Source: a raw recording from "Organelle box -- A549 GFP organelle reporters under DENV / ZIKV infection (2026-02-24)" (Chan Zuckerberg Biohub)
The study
Live A549 human lung adenocarcinoma cells, each well carrying one GFP-tagged organelle marker, are imaged in 3D every 6 h on a spinning-disk confocal in two uninfected wells, one Dengue-virus well and one Zika-virus well. The collection lets organelles and cell state be compared across these conditions.

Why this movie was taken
It is one field of an uninfected control well (B5), one of 17 uninfected fields with this marker. Left panel: GFP-tagged RAB11A, a marker for recycling endosomes, as the archive's maximum projection, which may not span the cells' whole depth; it is shown with gamma 0.7 and fixed contrast, and the brightest parts can saturate. Right panel: label-free phase of the same field, one plane, reconstructed from brightfield. Scale 0.352 µm per pixel. There are only 4 frames, at 0, 6, 12 and 18 h after the first frame, so cells can move, divide or detach unseen between frames. No correction for bleaching, drift or focus was added. The predicted nucleus and membrane channels are not shown, and no channel reports infection. Fields of one well may overlap and are not independent replicates.

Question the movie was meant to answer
Without virus, what do the RAB11A signal and the cells' number, shape and arrangement look like over 18 h, as a baseline for the infected wells?

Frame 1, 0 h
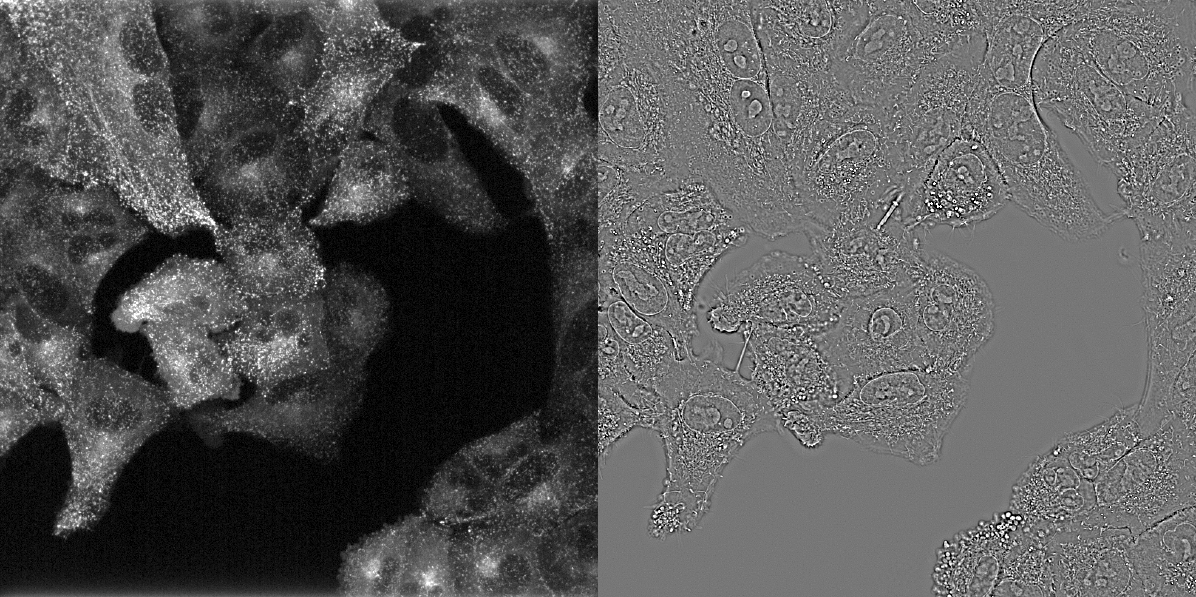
These A549 lung adenocarcinoma cells are recycling membrane through RAB11A-positive endosomes as they spread in a sheet that has not yet closed. In other work, GTP-bound RAB11A recruits effectors, such as FIP proteins linked to myosin V or dynein, that carry cargo like transferrin receptor and integrins between a compartment near the centrosome and the cell surface. The GFP tag shows where RAB11A sits, not how fast cargo moves.

Both pools appear here: fine puncta fill the cytoplasm, and several cells, clearest in the island at the lower right, concentrate signal beside the nucleus, probably the pericentrosomal recycling compartment. Nuclei exclude the marker. Puncta also crowd some free edges and pointed tips, consistent with delivery or retention there, though thicker or folded cytoplasm would also brighten a projection. Brightness differs strongly between neighbours, probably through unequal expression or cell thickness.

Phase shows mostly flat, adherent cells with distinct nuclei and nucleoli and granular cytoplasm, and no obvious mitotic rounding. A lobe of cells projects into a large cell-free space, so its border cells have room to spread. Later frames will show how far migration, division and RAB11A distribution change without virus, the baseline for judging Dengue and Zika wells.

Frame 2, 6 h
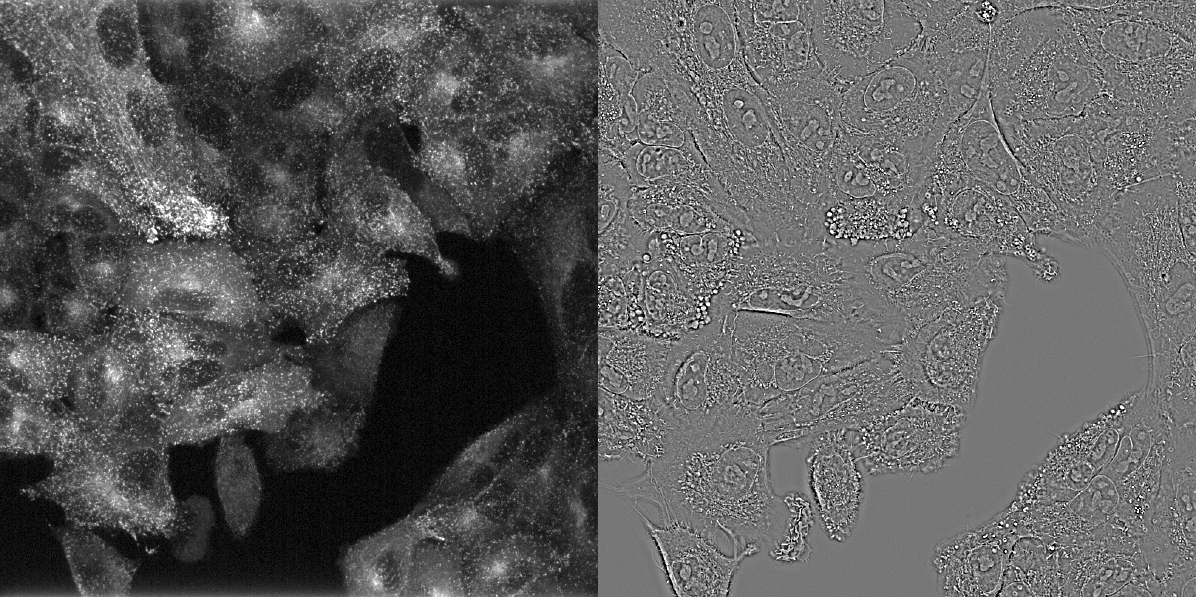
The uninfected cells are closing gaps by spreading and moving while keeping their recycling compartments organised. Bare substrate falls from about a quarter of the field to about 15%. The lobe that was nearly separate at 0 h is now continuous with its left-hand neighbours, and the slit at the upper right has largely filled. Lamellipodial crawling probably drives this, though division between frames cannot be excluded; no clear mitotic figure is visible.

RAB11A remains punctate, with juxtanuclear concentrations in several cells across the sheet, as expected of pericentrosomal recycling endosomes. In the bright elongated cell, puncta pack into a broader, blunter end, now close to twice as bright as its body. That end abuts neighbours, so this crowding does not require a free edge.

Beside it a compact mass of coarse granules, about 400 µm², has appeared where none lay at 0 h. It shows no nucleus and no RAB11A cluster of its own, so it is probably not recycling endosomes; lipid droplets, vacuoles or a blebbing, dying cell are possible.

Below the lobe, a raised spindle-shaped cell shows diffuse RAB11A with no clear nuclear shadow, and a small wrinkled body beside it is also dim and diffuse. Their origin went unseen.

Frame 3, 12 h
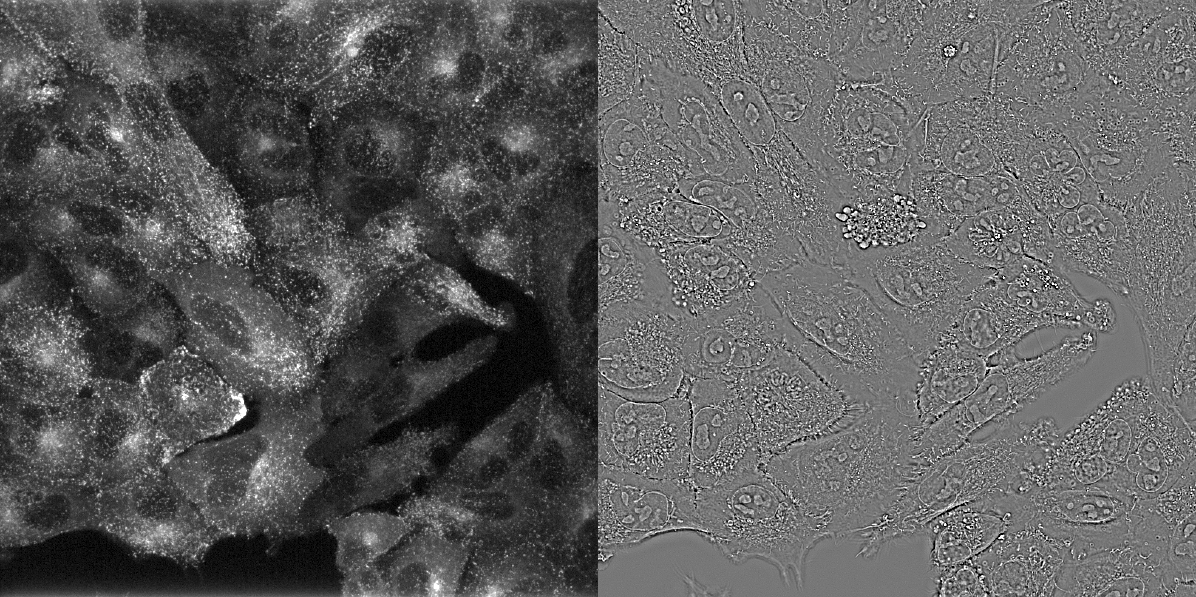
The uninfected cells are still closing the sheet. Bare substrate is down to about 6% of the field: the wide opening has become a slit as elongated cells from the lobe reach the lower-right island, and a separate strip stays open along the lower margin. Some of these bridging cells carry only dim, mostly diffuse RAB11A, so strong marker signal is not needed to advance. The tapered cell at the opening has also extended, with puncta along its process. Crawling is the likely driver; unseen divisions may contribute. The spindle-shaped cell cannot be traced.

Recycling endosomes redistribute as cells change shape. In the bright elongated cell, the dense terminal cluster has loosened into scattered puncta, but that end is still about 1.3 times as bright as the body. One polygonal cell now has RAB11A along its margin, strongest at a corner facing a narrow RAB11A-dark crescent. In phase, short fibres fan out from that corner, and the crescent lacks the smooth look of open substrate. This could be endosome delivery to an active or retracting edge, the fibres perhaps being retraction fibres, though a ruffle or fold would also brighten the projection.

Juxtanuclear pools persist elsewhere. The granule mass has become coarser and slightly larger, about 480 µm², with beads bulging from its rim. Faint, fine RAB11A signal fills its outline without a nuclear shadow, as if it were a cell body or fragment, perhaps dying.

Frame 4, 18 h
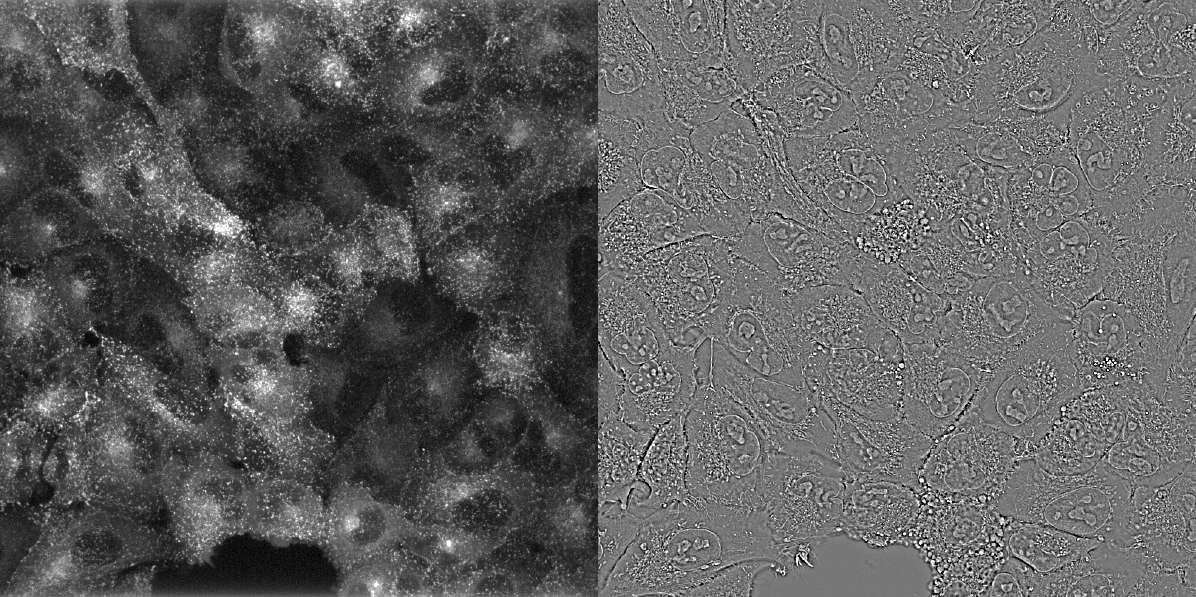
The uninfected cells have nearly completed the sheet, leaving about 2% of the field bare: the slit beside the lobe is now occupied by flat, nucleated cells, and a spread cell fills the left part of the lower opening. One sizeable gap remains there, with small holes where cells meet. Crawling into the space probably closed it, but the field also gained cells: about 37 nuclei at 0 h have become just over 50, and covered area per nucleus has not grown. Division or entry from outside must therefore have contributed, though no clear mitotic figure shows which.

The recycling system remains punctate and cell-wide, with juxtanuclear RAB11A pools in many cells, including some now occupying the former slit. RAB11A is again dense at the blunt end of a bright elongated cell, probably the one followed since 0 h, about 1.7 times its body, so this crowding weakens and returns. The polygonal cell's intense corner and rim are gone. An elongated cell there has puncta along its flank and tip, but its identity is uncertain. This fits a transient edge enrichment, or a ruffle or fold that flattened.

The central granule mass persists but is smaller, about 350 µm², with only faint RAB11A filling its outline, and another granular patch borders the remaining gap. Such granularity, strong cell-to-cell variation and fluctuating RAB11A crowding belong in the virus-free baseline.

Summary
RAB11A-positive endosomes return internalised membrane and cargo to the cell surface; in other work RAB11A and its effector FIP2 couple endosomes to myosin Vb (PMC6328864), and in A549 cells the RAB11 effector RCP supports migration and N-cadherin recycling (PMC5739595). Here uninfected A549 cells kept both a scattered punctate pool and a juxtanuclear pool while closing an open sheet. Bare substrate fell from about a quarter of the field at 0 h to about 15%, 6% and 2% at 6, 12 and 18 h. By 6 h the lobe had joined its left-hand neighbours, and a bright elongated cell packed RAB11A puncta into its blunt end. By 12 h dim, elongated cells had narrowed the opening to a slit, that terminal cluster had loosened, and a polygonal cell showed a bright RAB11A margin and corner. By 18 h nucleated cells filled the slit, the bright margin was gone, the elongated cell's end was dense again, and one sizeable gap plus small holes remained. Crawling probably carried cells into the space, but the field also gained cells, by division or entry that the 6 h intervals hide.

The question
The movie answers this partly. Without virus, RAB11A stays punctate, excluded from most nuclei and often concentrated beside them, with large differences between cells and fluctuating peripheral crowding (all frames; crowding clearest at 6, 12 and 18 h). Cells go from a broken sheet with a free-edged lobe at 0 h to a nearly closed one at 18 h. Nuclei counted by eye rise from about 37 to just over 50, with lobed, paired and edge nuclei making this approximate; proliferation cannot be separated from migration. No clear mitotic figure or widespread rounding and detachment appears, but other uninfected fields do contain rounded cells, some in pairs, so this field does not show the full baseline. One field cannot give the well's average, and a gamma-adjusted projection cannot give reliable RAB11A amounts. This movie has no infected cells, so virus effects cannot be judged.

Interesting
1. Covered area per nucleus stays near 850 µm² (about 880 at 0 h, 830 at 18 h) while the sheet closes. Cell gain, rather than cells spreading thinner, may therefore account for closure. Moderate confidence: counts are by eye in one field. Test: image every few minutes with a nuclear marker and separate divisions from entries. Compact RAB11A foci do not become more frequent per covered area, so closure brings no evident field-wide clustering.

2. RAB11A crowding at one elongated cell's end is strong at 6 h, weaker at 12 h and strong again at 18 h, whereas a polygonal cell's bright margin appears only at 12 h. Crowding could mark local cargo delivery, retraction, or a thick fold. The changes are clear, their cause is not, and the elongated cell's identity at 18 h is probable rather than certain. Test: examine z-slices with a membrane marker, and follow integrin or transferrin receptor recycling.

3. Coarse granules form a beaded mass in the sheet from 6 to 18 h, about 350 to 480 µm², absent there at 0 h. At 12 and 18 h faint RAB11A fills its outline without a nuclear shadow, so it may be a dying cell or fragment; lipid droplets or vacuoles are also possible. Moderately confident the granules are not mainly RAB11A endosomes, though phase is one plane. A similar beaded mass appears in a Dengue-well field, so it should not be read as a sign of infection by itself. Test: stain for neutral lipid, LAMP1 and cell death, then compare frequency across wells.

